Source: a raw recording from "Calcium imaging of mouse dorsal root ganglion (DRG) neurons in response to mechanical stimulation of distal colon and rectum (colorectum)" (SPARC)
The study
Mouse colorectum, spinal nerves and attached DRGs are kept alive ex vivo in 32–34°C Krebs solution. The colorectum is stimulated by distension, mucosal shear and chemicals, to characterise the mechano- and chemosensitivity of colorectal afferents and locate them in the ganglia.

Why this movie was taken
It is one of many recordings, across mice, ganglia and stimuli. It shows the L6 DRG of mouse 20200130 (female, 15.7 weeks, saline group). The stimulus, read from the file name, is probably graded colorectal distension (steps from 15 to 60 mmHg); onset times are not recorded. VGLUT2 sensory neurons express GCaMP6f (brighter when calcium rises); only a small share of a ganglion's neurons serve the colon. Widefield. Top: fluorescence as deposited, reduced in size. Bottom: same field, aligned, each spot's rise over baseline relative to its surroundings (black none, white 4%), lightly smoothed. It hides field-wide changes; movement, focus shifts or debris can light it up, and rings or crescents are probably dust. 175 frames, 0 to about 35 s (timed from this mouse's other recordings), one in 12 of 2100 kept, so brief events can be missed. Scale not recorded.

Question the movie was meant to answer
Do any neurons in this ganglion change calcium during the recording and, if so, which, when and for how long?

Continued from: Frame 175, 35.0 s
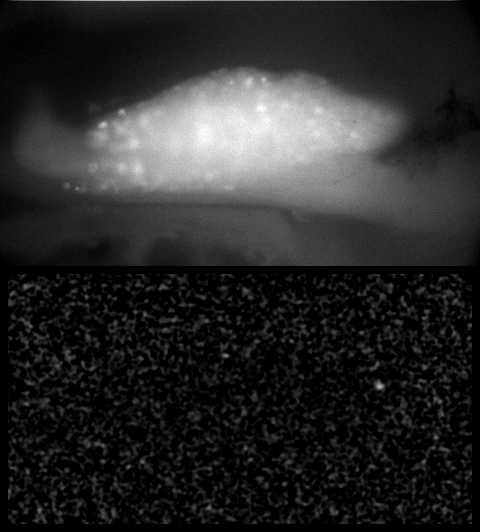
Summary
DRG sensory neurons carry signals from peripheral endings to the spinal cord. Spikes passing their ganglion can invade the soma, where voltage-gated channels admit calcium that GCaMP6f reports; pumps and mitochondria then clear it. In this L6 ganglion, most neurons in view showed no detectable change throughout.

The whole ganglion was displaced slightly four times, at about 7.2–12.2, 14.0–18.5, 20.4–25.1 and 26.8–32 s. Another probable distension recording of this ganglion shows a similar sequence, and published distension is four 5 s steps of 15–60 mmHg (PMC6513768), so these displacements probably mark the steps.

One neuron beneath the middle of the upper margin burst in every displacement. It made modest rises at about 8.2–11 s, 14.3–15.3 s and 15.9–17.7 s. Strong episodes followed from about 20.6 to 26 s, with a lull near 22.5 s, and from 26.8 s, still fading at about 1.2% at 35.0 s. A deeper neighbour rose separately at about 5.5–12 s, starting before the first displacement, and never returned.

A second site, at the end opposite the bright tapered one, was probably active during the last three displacements, at about 14.3–18.6, 20.4–25.7 and 26.8–32.6 s, more strongly in the last. It rose again from 33 s to the end. A further patch toward the lower margin at that end was active only at about 28.3–32 s.

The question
The movie answers this largely. One neuron almost certainly changed calcium: its compact signal returned at the same place in all four displacements, reached about 13% in the raw fluorescence relative to adjacent tissue, and dipped and recovered while the ganglion stayed displaced. Its deeper neighbour very probably did too: its time course differs and it stayed dark through the strong episodes. The opposite-end cell probably did; its first three episodes parallel the displacement, but its late rise while the first cell faded is hard to explain by a shared focus shift. The lower-margin patch is probably a fourth neuron, since the same spot brightened in a mucosal shear recording of this plane. The steady signals of the bright tapered-end somata faded as the tissue moved, so they are not evidence of firing.

The step times are inferred from tissue movement, field-wide changes and brief events could be missed, and weak episodes are uncertain. Without a pressure record, none of these cells can be called a colorectal afferent with certainty.

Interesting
1. The first neuron's responses grew across the four displacements. If these are rising pressures, it behaves like a low-threshold muscular afferent and the opposite-end cell, silent in the first, like a high-threshold one, as classified in earlier work (PMC6513768). The first cell's silence during mucosal shear in the same plane agrees with a muscular class. I am confident of the growth and moderately sure of the stimulus; sensitisation by repeated stretch is the rival. Synchronised pressure records, with steps in shuffled order, would separate them.

2. The two main neurons adapted differently. The first fired in separate bursts and began to fade about 0.8 s before the third displacement ended, whereas the opposite-end cell held a steady level until release. They may sense different aspects of stretch, although focus shifts could have flattered the steadier signal. Holding one pressure for 30 s, and moving the ganglion without distending the gut, would test both points.

3. The first neuron's calcium fell with a time constant of about 1.2 s from 24.3 s, but about 2.5 s after the long burst. Scattered late spikes or mitochondrial calcium release could prolong it. I am confident of the difference and unsure of the mechanism. Simultaneous soma electrophysiology, then blocking mitochondrial calcium handling at matched spike trains, would distinguish them.

